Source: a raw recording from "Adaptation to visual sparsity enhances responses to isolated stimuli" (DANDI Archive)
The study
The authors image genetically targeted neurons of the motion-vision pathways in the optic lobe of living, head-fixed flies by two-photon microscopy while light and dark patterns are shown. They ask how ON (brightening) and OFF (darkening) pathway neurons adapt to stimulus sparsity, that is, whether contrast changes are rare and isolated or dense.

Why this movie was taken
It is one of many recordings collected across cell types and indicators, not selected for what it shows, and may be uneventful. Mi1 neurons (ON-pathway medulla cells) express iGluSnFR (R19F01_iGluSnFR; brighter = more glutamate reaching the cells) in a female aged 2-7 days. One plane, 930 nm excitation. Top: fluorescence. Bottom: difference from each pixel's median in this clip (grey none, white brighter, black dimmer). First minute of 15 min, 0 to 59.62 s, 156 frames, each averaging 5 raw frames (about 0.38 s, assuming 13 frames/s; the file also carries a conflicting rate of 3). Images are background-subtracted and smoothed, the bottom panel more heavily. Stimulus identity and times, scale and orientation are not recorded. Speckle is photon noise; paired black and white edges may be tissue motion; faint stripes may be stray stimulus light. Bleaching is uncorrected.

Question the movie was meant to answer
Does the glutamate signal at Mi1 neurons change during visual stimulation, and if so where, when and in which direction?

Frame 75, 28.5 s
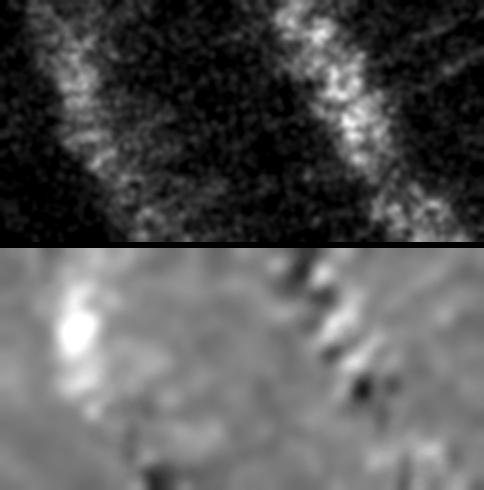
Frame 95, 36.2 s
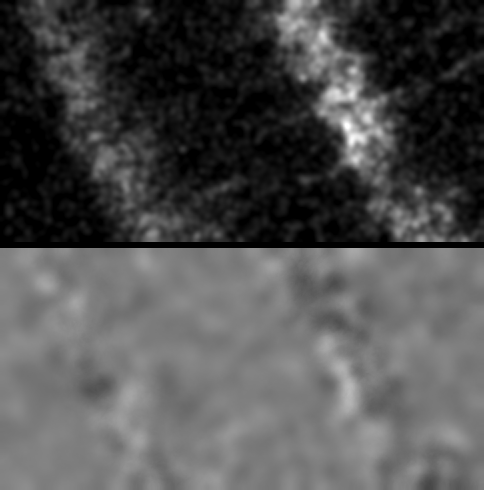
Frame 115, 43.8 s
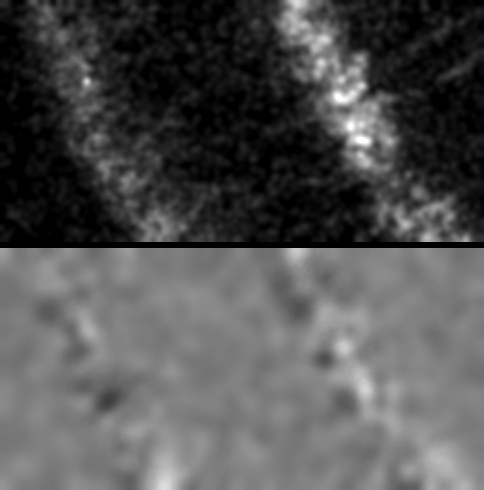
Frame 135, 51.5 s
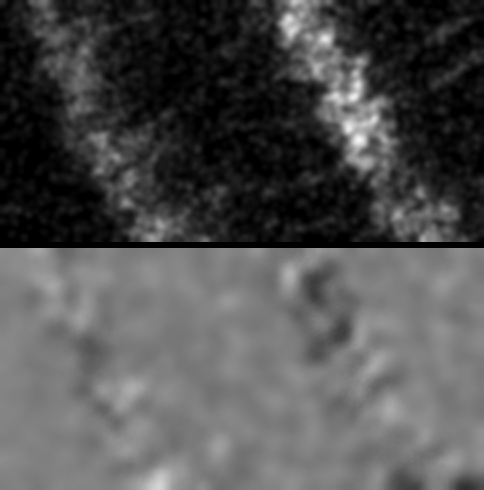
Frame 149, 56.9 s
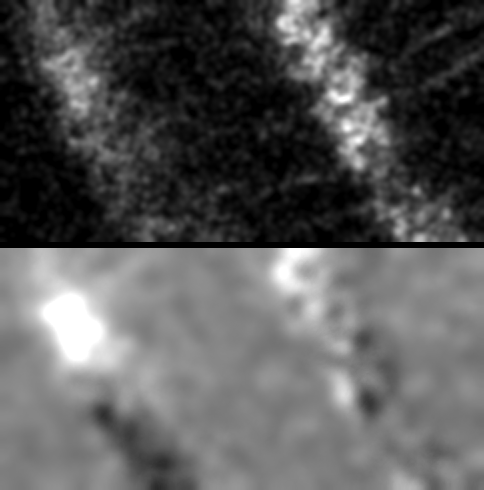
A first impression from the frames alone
Isolated, local glutamate events are larger than most layer-wide dark responses. Seen: the travelling gains reach about half to three quarters above the median (28.5, 39.2, 46.9, 56.9, 57.3 s). Most layer-wide rises between 5 and 15.4 s average about a fifth to a third, although 13.5 s exceeds half. The local figures are peaks and the layer-wide ones are averages, so the comparison is not yet fair. Inference: glutamate input to Mi1 may be stronger when contrast change is local and rare, through weaker surround inhibition or less adaptation. That would place a sparsity effect upstream of Mi1, in the L1-like input, which is the subject of the study.

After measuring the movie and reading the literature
Sweeping glutamate peaks beat flicker in one fly
In this fly, all four glutamate waves that swept along one layer of Mi1 cells peaked higher than any of six rises during whole-layer flicker, but none of four other flies clearly showed the higher peak, and unknown stimulus contrast leaves the cause untested.

The test that would decide the cause cannot be run: stimulus contrast, size and timing are not recorded and unaveraged frames were not available. What follows concerns size of response, not mechanism.

Mi1 cells receive glutamate, largely from L1, that rises in darkness and falls in light on their M1 and M5 dendrites (PMC6845231). In this fly the dim layer first alternates as a whole, then four fronts cross it between 28 and 58 s. In-plane motion predicts changes of at most 4%, against peaks up to 105%.

The observation holds in this fly. In identical regions and with one baseline, sweeps average 0.57 and flicker 0.36. All four sweeps exceed all six flicker cycles, and all 12 regions agree. The result survives other region heights, shifted windows and a local baseline. Averaging the whole layer nearly removes it (0.38 against 0.33), as expected for a front that fills only part of the layer. The full trough-to-peak swing differs less, by 1.25-fold.

Other flies limit the claim. On the common baseline, none of four clearly repeats the higher peak (0.89, 1.32, 0.90, 0.85). Two results point the other way: swing is larger for sweeps in three of these four, and so are peaks above a local baseline. Across five flies swing favours sweeps in four, but the fly-level test is not significant (p=0.44). Fly 765 responds only weakly. Flies 889 and 944 often dip before the peak (43/48 and 37/48 region-events); the main fly does so in 23 of 48.

The cause is untested. One corner of the main movie is noisier when the layer dims during flicker, but not in the sweeps, which suggests different screen luminance. The noise overlaps between peaks and troughs, and other regions and movies do not show it. I favour unmatched stimuli with variation between flies (about 60%), then an antagonistic surround or size effect (about 30%). Adaptation to sparsity is less likely (about 6%): flicker peaks fall in 796 and 765, where baselines drift, but not in the main fly, 889 or 944. Rarity and area changed together, so this clip cannot separate them. Because the layer is unidentified, L1 is an inference.

Averaging five raw frames probably trims brief sweeps more than flicker. Fixed order in a one-minute excerpt confounds time with stimulus. The nearest opened work, PMC6845231, already shows the light/dark glutamate signal; what is left is the local-versus-layer-wide comparison. The source's theme is related, but its paper could not be opened.

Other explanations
1. Antagonistic surround or other stimulus-size effect (about 30%). For: larger swing in 4 of 5 flies; PMC13211874 cites centre-surround organisation of lamina and medulla cells. Against: fly-level p=0.44; contrast, size and speed unknown; no size series.
2. Adaptation to sparsity upstream of Mi1 (about 6%). For: rare sweeps follow dense flicker; the source abstract reports sparsity-dependent early responses; flicker peaks fall in two other flies (796: 0.37, 0.36, 0.44, 0.28, 0.20, 0.13; 765: 0.37 to 0.25), though slow baseline drift is visible there. Against: no steady fall in the main fly, 889 or 944; density and area are confounded; the abstract's positive response to both polarities cannot be tested without stimulus polarity, and sweeps in 889 and 944 include strong dips (mean trough -0.27, -0.21).
3. Glutamate from a cell other than L1, such as Mi9, if this layer is M9/10 (about 3%). Layer not identified. Mi9 appears glutamatergic and OFF-responding (PMC5435463). Against: Mi1 iGluSnFR in M9/10 was weak and rose to both ON and OFF, whereas M1/M5 changed in opposite directions (PMC6845231).
4. Motion, saturation or display (about 1%): checks argue against it.

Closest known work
Nearest: PMC6845231 (opened), iGluSnFR on Mi1 with 5 s full-field flashes. Same: glutamate up to OFF and down to ON in M1/M5. Differs: the passages read give no local, moving or sparse stimulus. Left as new: only the local-versus-layer-wide size comparison, which is unmatched.
PMC6823504 (opened): iGluSnFR with the same R19F01 driver in Mi1 at about 13 Hz, L1 named as a main glutamatergic input; full-field flicker only.
PMC13211874 (opened): C2/C3 feedback and possible inhibitory surrounds; no Mi1 glutamate imaging in the passages read.
PMC5435463 (opened): Mi9 apparently glutamatergic, input to T4; basis for rival 3.
PMC11450186 (opened): spatially pooled luminance gain control in Tm1/Tm9 through GluClα; related principle, different cells.

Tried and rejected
Motion as cause. Peak-versus-average bias as the whole explanation. Window choice: main-fly peak ratio stable for shifts of -1 to +2 frames, but in 796 it falls from 1.33 to 0.92. Column spacing to name the layers (inconclusive). Stray-light readout: only in one corner of the main movie. My first description of sweeps as mainly dip-then-rise was too broad for the main fly (23/48). Literature searches on surrounds added only PMC13211874.
Processing: each frame averages 5 raw frames, which could lower brief sweeps more than flicker (inference). Background subtraction, smoothing and floor clipping could alter amplitudes by unmeasured amounts. Single-plane imaging cannot exclude small axial shifts. The one-minute excerpt gives only 4 sweeps and 6 flicker cycles in fixed order, so time and stimulus are confounded.

